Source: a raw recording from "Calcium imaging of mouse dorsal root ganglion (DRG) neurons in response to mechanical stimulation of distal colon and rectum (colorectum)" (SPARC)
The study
The authors keep the colorectum, spinal nerves and DRGs connected ex vivo in warm Krebs solution, stimulate the colorectum mechanically and then chemically, and image single DRG neurons to characterize colorectal afferents and where they lie.

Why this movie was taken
It is one of many recordings across ganglia, mice and stimuli, not chosen for what it shows. It films the T12 DRG of a male mouse, 17.2 weeks, saline group. The stimulus, read from the file name, is probably graded colorectal distension (15 to 60 mmHg steps); onset times are not recorded. VGLUT2 sensory neurons express GCaMP6f (brighter when calcium rises); only a small share of a ganglion's neurons serve the colon. Top: widefield fluorescence, reduced in size. Bottom: same field, aligned, each spot's rise over its baseline relative to its surroundings (black none, white 4%), lightly smoothed; it hides field-wide changes, and movement, focus shifts or debris can light it up. Rings or crescents there are probably dust. 175 frames, one in 12 of 2100, over about 35 s (timed from this mouse's other recordings), so brief events can be missed. Scale not recorded.

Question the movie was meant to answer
Do any neurons in this ganglion change their calcium signal during the recording, and if so where and when?

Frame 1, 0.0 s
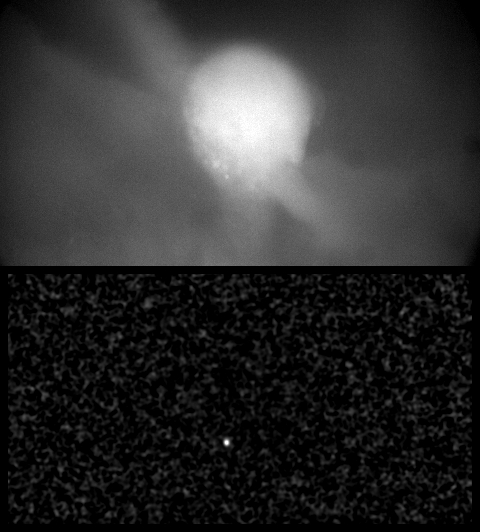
The T12 ganglion is a packed cluster of sensory neuron cell bodies, glowing as a rounded mass with paler nerve or root trunks leaving it at two opposite ends. Each neuron sends one branch to the periphery and another to the spinal cord. In colonic afferents, stretch of the gut wall opens mechanically gated channels at the endings; if spikes form and reach the soma, voltage-gated calcium channels open and GCaMP6f brightens. Distension therefore asks which few VGLUT2 neurons here are colonic, since most should serve skin, muscle or other viscera. The ganglion's broad glow mostly sums resting indicator fluorescence from many overlapping, out-of-focus cells, so it says little about firing.

Most of the ganglion shows no local calcium rise now, only noise-level flicker. One spot is already well above its own baseline, and it coincides with a small, discrete bright body at the ganglion's margin, near where a trunk leaves. It is probably a single neuron with raised calcium, either firing spontaneously or responding to a stimulus begun before or at the start. A neighbouring group of bright bodies stays dark in the map, which argues against a shared shift in focus or position. Whether the signal decays or repeats will test this reading.

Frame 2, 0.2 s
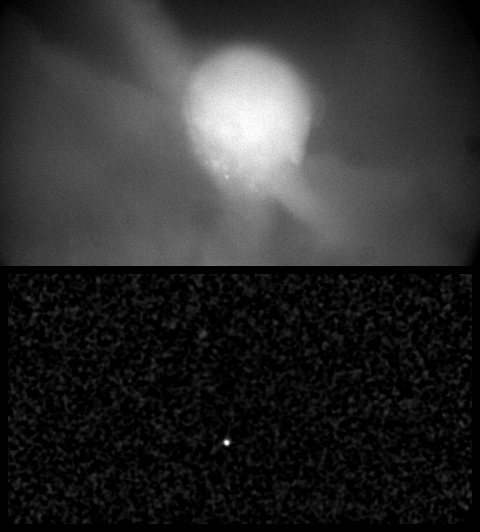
The same neuron at the ganglion's margin still holds its calcium above baseline, and no other cell has clearly joined it. Its spot persists in the same place in both frames while the flicker around it changes, so this is a real local signal rather than chance noise. Persistence over 0.2 s says little about firing, though. In sensory neuron cell bodies, calcium clearance and GCaMP6f unbinding commonly take from a few tenths of a second to seconds, so the glow could be the tail of an earlier burst as easily as continuing spikes. The map is also at its 4% ceiling here, which could hide a modest rise or fall.

The rest of the ganglion remains quiet. A faint, soft spot near its upper edge stands a little above the flicker in both frames. It is far weaker than the marginal neuron and lies on a tissue edge, so it does not yet count as a second responder.

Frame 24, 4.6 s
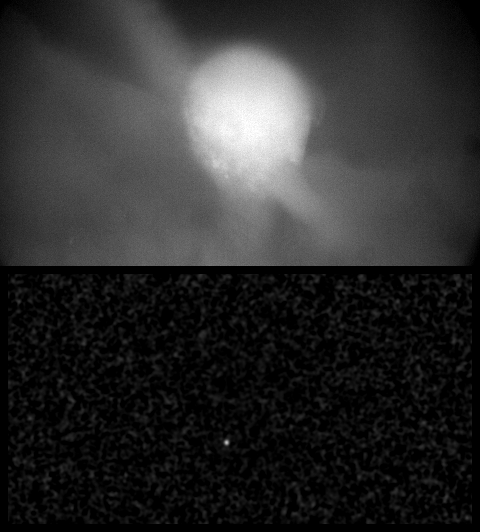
The marginal neuron's calcium is falling, slowly and unevenly at first and then faster. Its spot stays near the map's ceiling for about a second, sags to roughly three quarters of its height by 3.4 s, recovers by 3.8 s, and is down to about two thirds by 4.6 s. The matching body in the ganglion loses brightness in step. A few extra spikes could top up the calcium in this way, but the wobble is too small to prove it.

A decline lasting over four seconds is too slow for GCaMP6f unbinding after one spike. It would fit sparse continuing firing, or a large earlier load being cleared by membrane and ER pumps while mitochondria release stored calcium. With no sharp rise seen, bleaching or a slight focus change affecting a small bright particle remains possible, although its bright neighbours keep their contrast and the tissue stays nearly still.

The faint spot at the upper edge lasts until about 2.4 s, sinks toward the flicker by about 3 s and then only wavers there. It never sharpens into a cell, so there is still no sign of neurons being recruited here.

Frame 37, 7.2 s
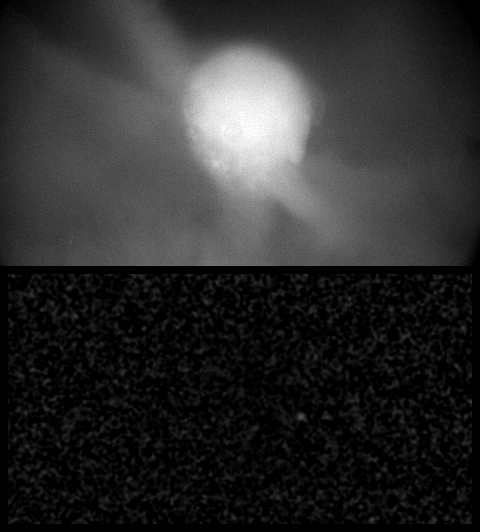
The marginal neuron clears most of its calcium, but not quite all of it. Its signal falls fastest between about 4.4 and 5.6 s, from three quarters of its starting height to about a third, then creeps down more slowly and is still slightly above its surroundings at 7.2 s. The matching body fades almost into the ganglion's glow while nearby bright bodies keep their contrast. Sparse firing that held calcium up has probably stopped, leaving pumps to clear the load in a second or so, with a slow tail. A mitochondrial plateau that ran out could give the same shape. A small particle leaving focus is still possible, and a second rise in the same place would argue against it.

A weaker second site appears on the ganglion's opposite flank, beside the other trunk. It comes and goes from about 4.6 s and becomes compact and clear at 7.0 to 7.2 s. It lies on a sharp tissue edge, but the tissue hardly moves in this interval, so a dim or deep neuron adding a little calcium now explains it somewhat better than edge movement.

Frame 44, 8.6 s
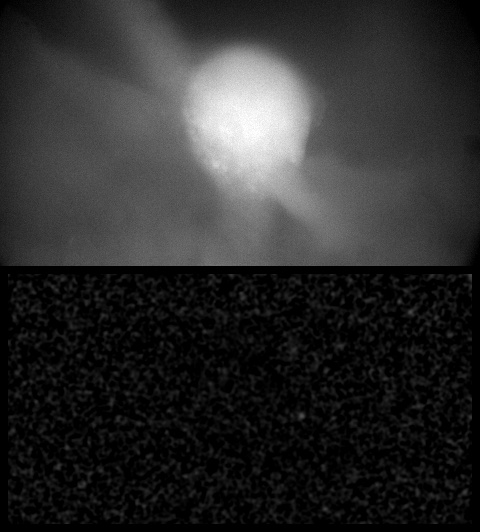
The flank site beside the other trunk now holds a small, steady signal, probably a dim or partly hidden neuron. It rises until about 7.4 s, stays level to 8.2 s and eases slightly by 8.6 s, well below the map's ceiling. A neuron could hold such a plateau by firing slowly, each spike adding calcium before the last load is cleared.

At 8.2 to 8.4 s the whole preparation makes a small, abrupt shift and then stays displaced. Such a shift could be the gut being loaded and tugging on its nerves, but no pressure record confirms this. It also tests the flank signal: the site brightened a second earlier, while the tissue was still, and does not jump with the shift, which weakens movement as its cause. A faint, diffuse patch higher on the same flank stays close to the flicker and carries little weight.

The first marginal neuron keeps only a small tail of its early load, roughly a tenth of its starting height, with no second rise, and no group of cells is recruited.

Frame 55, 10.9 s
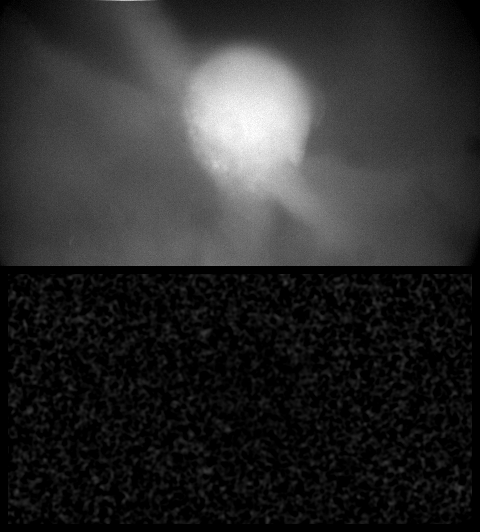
The ganglion falls quiet. The marginal neuron's last calcium tail reaches baseline at about 9 s, so its early load took some four to five seconds to clear once it began falling quickly. That slow tail suits pumps and stores finishing a large load better than a cell switching off at once.

The flank site beside the other trunk weakens from 8.9 s and is close to the flicker by 9.7 s. Its clearest phase lasted about two and a half seconds. The tissue holds nearly still while it fades, so an edge settling back is not a good explanation. A neuron that stopped firing slowly would look like this, since so small a load can be cleared within a second, but the signal is too weak to be sure.

The preparation stays in the shifted position it took at 8.2 s. If that shift marks the start of a distension step, the step recruits no cell here: the two signals seen so far both began before it and ended during it. Deep cells or responses too small to exceed the noise could still be missed.

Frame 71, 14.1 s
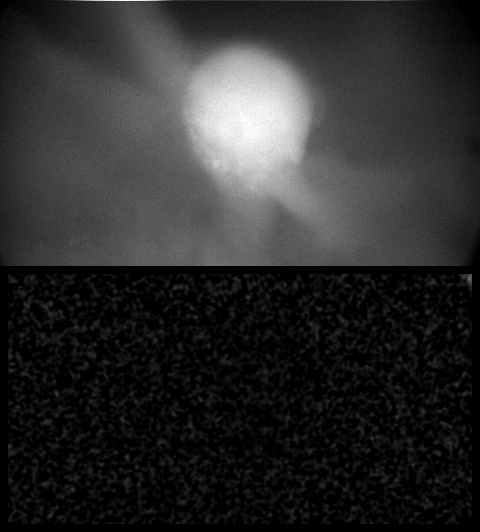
The ganglion stays quiet: no neuron raises its calcium above the flicker between 10.9 and 14.1 s. This is what resting sensory neurons are expected to do, since most DRG cell bodies fire little without input from their endings. The marginal neuron has now been at baseline for about five seconds, so its early signal looks like a single episode rather than regular spontaneous bursting. The flank site does not return either.

The preparation jumps back at about 13.3 s toward where it lay before 8.2 s. The displacement therefore lasted 5.0 s, the length of each pressure step in a closely similar mouse preparation [PMC6513768]. It was probably the first and weakest distension step, passed on to the ganglion as a slight pull. If so, that step excited no visible neuron here, which would suit afferents with higher thresholds or a T12 ganglion with few colonic cells.

A weak glow that flashes in the far corner of the field, well away from the ganglion, is probably an alignment edge effect.

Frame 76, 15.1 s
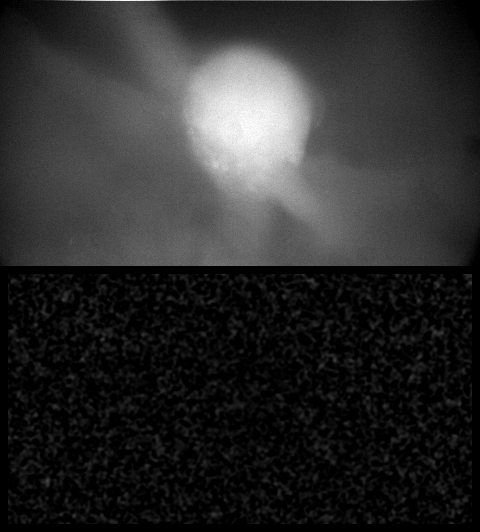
The ganglion's neurons did not visibly change between 14.1 and 15.1 s: no cell body raises its calcium above the flicker. The marginal neuron has now been silent for about six seconds. What did change is the preparation, which shifts again at 14.9 to 15.1 s in the same direction as before and a little further. Coming about 1.7 s after the last return, this is probably the start of a second, stronger distension step. No neuron answers in its first instant.

If the marginal neuron is a colonic afferent, it is probably receiving too little stretch to fire, although one moment cannot decide this. A few isolated spikes could also go undetected, because each adds little calcium to a large soma and the out-of-focus glow dilutes it further. The weak glow in the far corner, away from the ganglion, fades over about half a second, with no tissue there to account for it, which supports its reading as an alignment effect.

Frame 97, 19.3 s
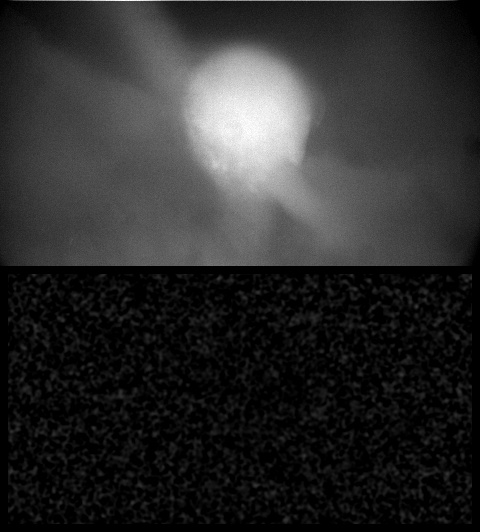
The ganglion's neurons did not visibly change between 15.1 and 19.3 s, although the preparation stays shifted throughout, probably because the colon is being held distended. No cell body clearly holds a local calcium rise, and the early marginal neuron has now been at baseline for about ten seconds. The flank site flickers a little around 17 to 18 s, too weakly to count as a response.

The flicker is weaker over the bright ganglion than around it, so a strong, in-focus response like the first would probably have been seen, though deep or sparsely firing cells could still be missed.

Such silence would not be surprising even during distension. Mouse colorectal afferents reach T10 to L1 through the splanchnic nerve, so T12 lies within the supply. However, low-threshold muscular stretch endings are scarcer in that pathway than in the pelvic one, and adapt faster, while many splanchnic afferents need noxious stretch [PMC6288476, PMC12401814]. A mild step might therefore leave this ganglion quiet.

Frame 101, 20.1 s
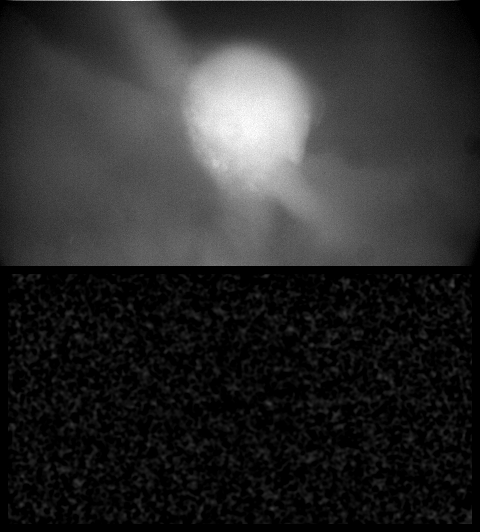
No neuron in the ganglion has clearly responded between 19.3 and 20.1 s, and the early marginal neuron and the flank site both stay near baseline. The main event is mechanical: at 19.7 to 19.9 s the whole preparation drops back, ending a displacement of nearly five seconds. This is probably the release of the second distension step. No cell fired visibly during that step or at its release.

A very faint spot appears inside the ganglion at 19.9 s, on the side toward the trunk near the flank site, and is still there at 20.1 s. A deep neuron beginning to fire could look like this, because overlying glow would dilute its GCaMP6f rise. But the spot is no stronger than the flicker outside the ganglion, no cell body brightens there in the raw image, and it arrives just as the tissue moves, so slight movement is the likelier cause.

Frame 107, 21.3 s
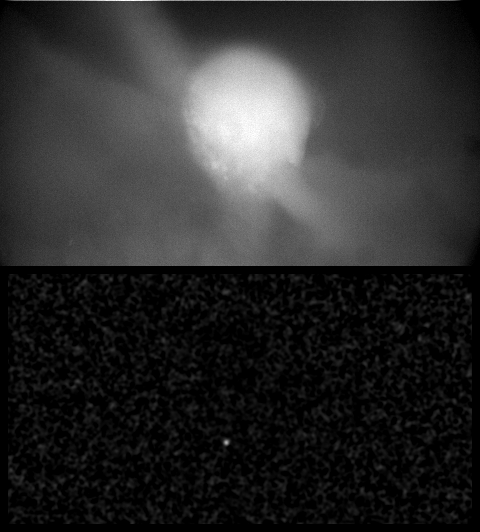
A neuron at the ganglion's margin is loading calcium again, and it is probably the same cell that was active at the start. The signal begins to lift at about 20.5 s, is clear by 20.9 s and strengthens to 21.3 s without shifting. It coincides with a small body that stands out more clearly in the raw image, beside the cluster of bright bodies, which stays dark in the map.

The cell was silent for more than 11 s, so the early episode was not a single event. A return at the same place also weakens the lost-particle explanation. GCaMP6f usually rises within about 0.1 s of one spike, so this longer climb suggests several spikes adding calcium faster than pumps clear it.

The preparation shifts a third time between 21.1 and 21.3 s, further than before, probably as a stronger distension step begins. The neuron's calcium was rising at least half a second earlier, while the tissue was still, so the shift did not create the signal. Either the cell fires by itself, or gut pressure rises before the tissue visibly moves. No other neuron joins, and the faint inner spot from 20.1 s is lost.

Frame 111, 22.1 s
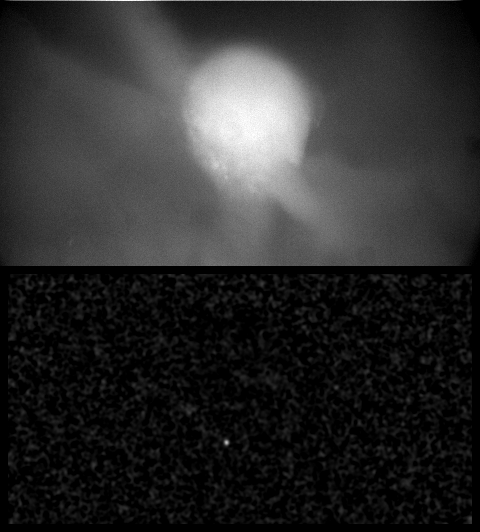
The marginal neuron now holds its calcium high: the signal strengthens until about 21.7 s, then changes little through 22.1 s, always in the same place and on the same small body. It levels off at roughly 70% of its early height, below the map's ceiling, so the plateau is real. Calcium entry has probably come close to balancing removal by membrane and ER pumps, as repeated spiking would produce. One short burst followed by slow clearance could also look steady over only 0.8 s. The preparation meanwhile holds its third shifted position. Steady firing would suit a slowly adapting or high-threshold stretch ending during a held distension, but the signal began before the shift, so ongoing spontaneous activity fits as well.

No second neuron clearly joins. Faint, diffuse patches over the ganglion, one near the margin away from the active cell and one toward the opposite flank, appear just after the third shift. They are barely above the flicker and lack a cell body's compact outline, so tissue movement or blurred deep fluorescence explains them at least as well as recruitment.

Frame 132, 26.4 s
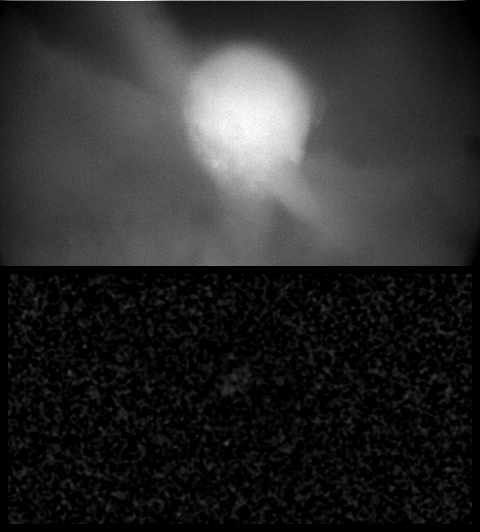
The marginal neuron is losing its second calcium load. Its signal dips near 23.3 s, recovers by 24.3 s, then declines steadily and is down to about a third of this episode's height at 26.4 s. The partial recovery, much as in the first episode, suits a few added spikes. After that, spiking has probably slowed or stopped, leaving pumps to clear the load over about two seconds.

The preparation drops back at 26.4 s, ending a third displacement of about 5 s. The neuron's calcium had been falling for two seconds by then, so release of the stretch did not start the decline. An ending that adapts during a held distension would behave this way, and so would a spontaneous burst that ran out.

Inside the ganglion, one diffuse patch has persisted since 22.9 s and moves toward the active margin from about 24.9 s. This is too lasting for flicker, but it is much broader than the marginal cell and changes place and outline. Several deep neurons blurred by overlying tissue could produce it; a slow shift in the ganglion's brightest region seems at least as likely.

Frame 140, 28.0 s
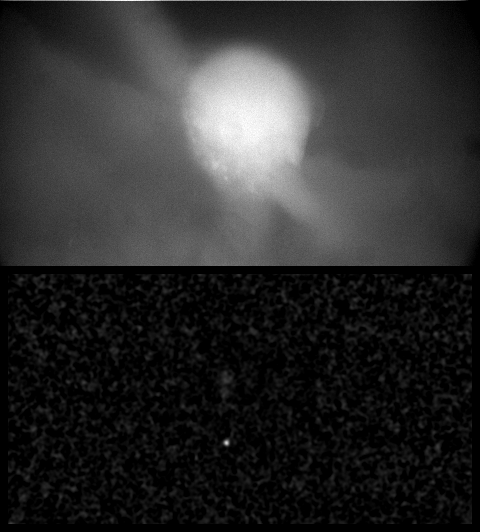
The marginal neuron starts a third calcium load before the second is fully cleared. Its signal reaches a low point at about 26.8 s, still a little above baseline, is climbing again by 27.0 s and at 28.0 s regains the second episode's height, as the same small body stands out again in the raw image. The rise takes about a second, so renewed spiking is probably adding calcium faster than pumps remove it. This is a brief lull rather than a true silence, against more than 11 s of silence before the second episode.

The preparation shifts a fourth time at 27.8 to 28.0 s, about 1.5 s after the last return, probably as a further distension step begins. As at the third shift, the neuron's calcium leads it, here by about 0.8 s, and climbs while the tissue is still. Movement therefore did not create the rise. The cell may burst by itself, or pressure may build before the tissue moves. The bright neighbours stay dark in the map.

The diffuse inner patch persists, narrows and breaks into two weak parts without a cell-like outline, so it still does not count as a second responder.

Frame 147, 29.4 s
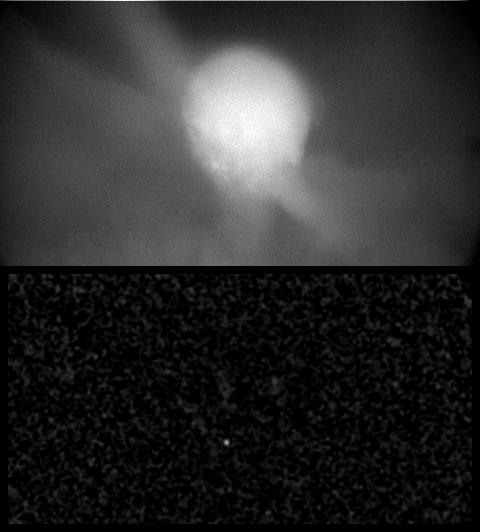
The marginal neuron keeps its third calcium load but lets it sag and then partly rebuilds it. Its signal eases from 28.2 s, is down to about two thirds of its 28.0 s height at 29.2 s and jumps partway back by 29.4 s. The decline suits spiking that thins out while pumps continue clearing calcium. The recovery, within about 0.2 s, is fast enough for GCaMP6f reporting a few new spikes. With earlier dips and incomplete clearing near 26.8 s, this suggests that the second and third episodes may be one irregular train. The preparation holds its shifted position throughout, so neither movement nor a visible change of stretch explains the dip; the cell's own firing, or an ending that does not follow pressure smoothly, is likelier.

Within the ganglion, the old diffuse patch weakens, while another broad patch is clearer toward the opposite flank by 29.0 s. Neither resolves into a cell body, and this waxing and waning favours slow tissue or focus shifts over recruitment, although blurred deep neurons remain possible.

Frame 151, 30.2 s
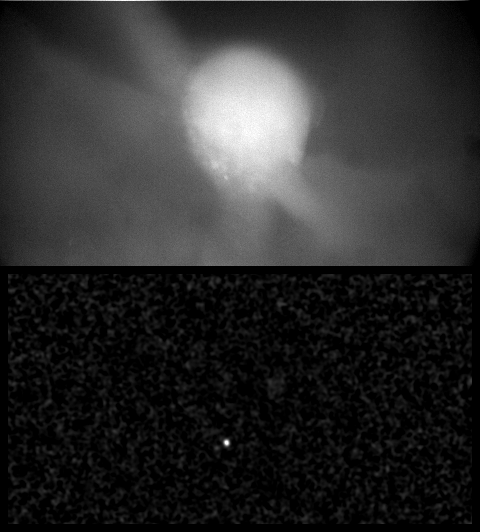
The marginal neuron has fully rebuilt its calcium load. Its signal climbs at every step from 29.4 to 30.0 s, reaching the map's ceiling by then and staying there at 30.2 s, and the same small body stands out sharply in the raw image. A climb of most of a second is too long for one spike's GCaMP6f rise, so repeated spikes are probably adding calcium faster than pumps remove it. This supports an irregular train that thins and then picks up again, whether driven by the ending in the gut or by the cell itself.

The nearby bright bodies keep their usual contrast and the preparation stays in its shifted position, so neither focus nor movement explains the growth. It comes about two seconds into the hold rather than at its start, which a simple response to the onset of stretch would not predict.

A very faint spot appears just beside the active cell at 30.0 and 30.2 s, but two smoothed frames near the flicker cannot establish a second neuron. The diffuse inner patch fades, and the one toward the opposite flank stays weak and broad.

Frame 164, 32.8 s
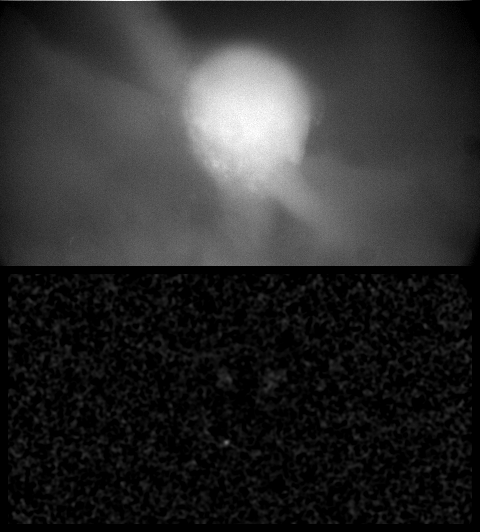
The marginal neuron is clearing its calcium again. Its signal starts at the map's ceiling at 30.2 s, pauses at about 31.0 s, is down to roughly half by 32.0 s and remains at about 40% at 32.8 s, while the small body merges back toward the ganglion's glow. After the pause near 31 s it shows no real rebound, so spiking has probably become sparse, leaving membrane and ER pumps to remove the load. The slow tail could be mitochondrial release or a few remaining spikes.

The preparation begins to drop back at 32.8 s, ending a fourth displacement of about 5 s. As in the previous hold, the neuron's calcium had been falling for well over a second by then, so release did not start the decline. The fall is too large for focus alone, because the bright neighbours lose little contrast before the drop.

The possible neighbour from 30.2 s is gone, favouring noise. Two broad patches inside the ganglion strengthen together by 32.8 s, where similar ones appeared before; without cell outlines, tissue or focus drift remains likelier than recruitment.

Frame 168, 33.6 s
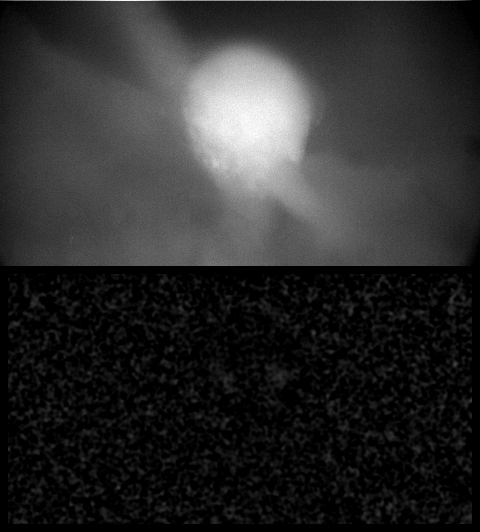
The marginal neuron has nearly finished clearing its third calcium load. Its tail shrinks to about a third of the early height at 33.0 s and is only slightly above its surroundings at 33.4 and 33.6 s, more than three seconds after the load was at its height. The last few spikes have probably stopped or become rare, so the pumps face little new entry. A mitochondrial release phase running out would look the same. The preparation completes its return at 33.0 s, and the nearby bright bodies soften only slightly, so focus or movement can account for little of the fall. Given the brief lull near 26.8 s, a low signal this short does not show that the train has ended.

No other neuron takes over. The two broad patches inside the ganglion are strongest around 33.2 s, just after the tissue moves, then weaken by 33.6 s. Their roughly shared rise and fall, without cell outlines, still suits tissue or focus drift better than two groups of deep neurons firing together.

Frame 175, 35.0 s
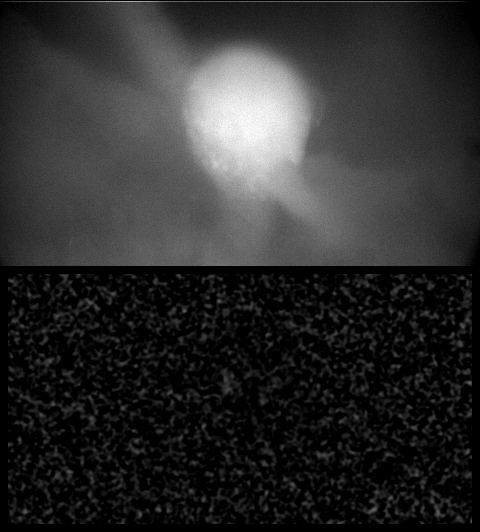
The marginal neuron stays low from 33.6 to 35.0 s, holding only a faint remnant of its third load, so calcium entry has not clearly resumed as the recording ends. A remnant of about a sixth of the load's height could be slow store release, a rare spike, or a slightly changed focus after the tissue returned. The low signal already outlasts the lull near 26.8 s, so the late train has probably paused or ended, although the cell was once quiet for more than 11 s before firing again.

The two broad patches inside the ganglion now part ways. The one toward the opposite flank weakens, while the one nearer the active margin persists and looks a little stronger and narrower at 34.8 s. This weakens my argument from their shared rise and fall, and a deep neuron blurred by overlying tissue becomes slightly more plausible, but no cell body brightens there. Flicker rises everywhere at 35.0 s, probably from less smoothing at the end.

Overall, one neuron convincingly changes its calcium, early and again from about 20.5 s. Its late activity spans the two largest of four probable distension holds, but it rises before each tissue shift and was also active before any of them, so a link to distension remains unproven.

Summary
Each DRG neuron links a peripheral ending to the spinal cord. When spikes reach its cell body, voltage-gated calcium channels open and GCaMP6f brightens; pumps and stores then lower calcium again.

One small body at the T12 ganglion's margin, near a trunk, carried the convincing activity. Its calcium was high at 0.0 s, fell fastest from about 4.4 to 5.6 s and reached baseline near 9 s. After more than 11 s of silence it rose from about 20.5 s, held high, dipped almost to baseline at 26.8 s, climbed again by 28.0 s, sagged around 29 s, peaked at 30.0 s and had nearly cleared by 33.6 s. These shapes probably reflect irregular trains of spikes, although spikes were not recorded. A weaker site on the opposite flank, clearest from 7.2 to 9.1 s, may be a second neuron. Broad patches inside the ganglion from about 22 s had no cell outline.

The whole preparation was also displaced four times, at about 8.2–13.2, 14.9–19.7, 21.2–26.3 and 27.8–32.8 s, the later two furthest. Four holds of about 5 s match the pressure steps of a closely similar preparation [PMC6513768]. A second distension recording of this ganglion shows a similar pattern; two mucosal-shear recordings do not. They are probably the distension steps.

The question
Yes, one neuron very probably changed its calcium: the small marginal body, raised from 0.0 to about 9 s and from about 20.5 to 33.6 s. The frames at 0.0 and 29.4 s show its signal at the same site; those at 10.9 and 20.1 s show it absent. Its compact shape, fixed place and steady neighbours, and rises that begin while the tissue is still, favour a cell over movement. The flank site at 7.2 and 8.6 s is a possible second responder.

The movie cannot show that distension drove this activity. The neuron was active before the first probable step and silent through the first two, and it began rising some 0.6 to 0.8 s before the third and fourth tissue shifts. Deep or weak responders could be missed.

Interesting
1. The neuron's late activity spans the two largest probable steps. It could be a high-threshold colonic afferent, with pressure building before the tissue moves, or a spontaneous burster that coincided. In the other distension recording of this ganglion, another cell also rises about 0.7 s before the third shift, which slightly favours the first. My confidence in distension steps is moderate to high, in a driven response low to moderate. A synchronised pressure record, then blocking conduction between colon and ganglion, would separate these.

2. Within the fourth hold the neuron's calcium sagged and then rebuilt, while tissue position stayed steady. Irregular spiking could do this, as could slow mitochondrial release on top of sparse spikes. I am fairly sure of the shape, unsure of the cause. Electrical recording with full-rate imaging, then blocking mitochondrial calcium exchange, would test it.

3. The flank site brightened while the tissue was still and did not jump with the first shift. A similar weak signal appears at the same place in a shear recording of this ganglion. A dim or deep neuron with slow ongoing firing could cause it, but so could a fixed tissue edge; my confidence in a neuron is moderate to low. Confocal or two-photon imaging with a calcium-insensitive reference label would decide, and would also test the broad inner patches.

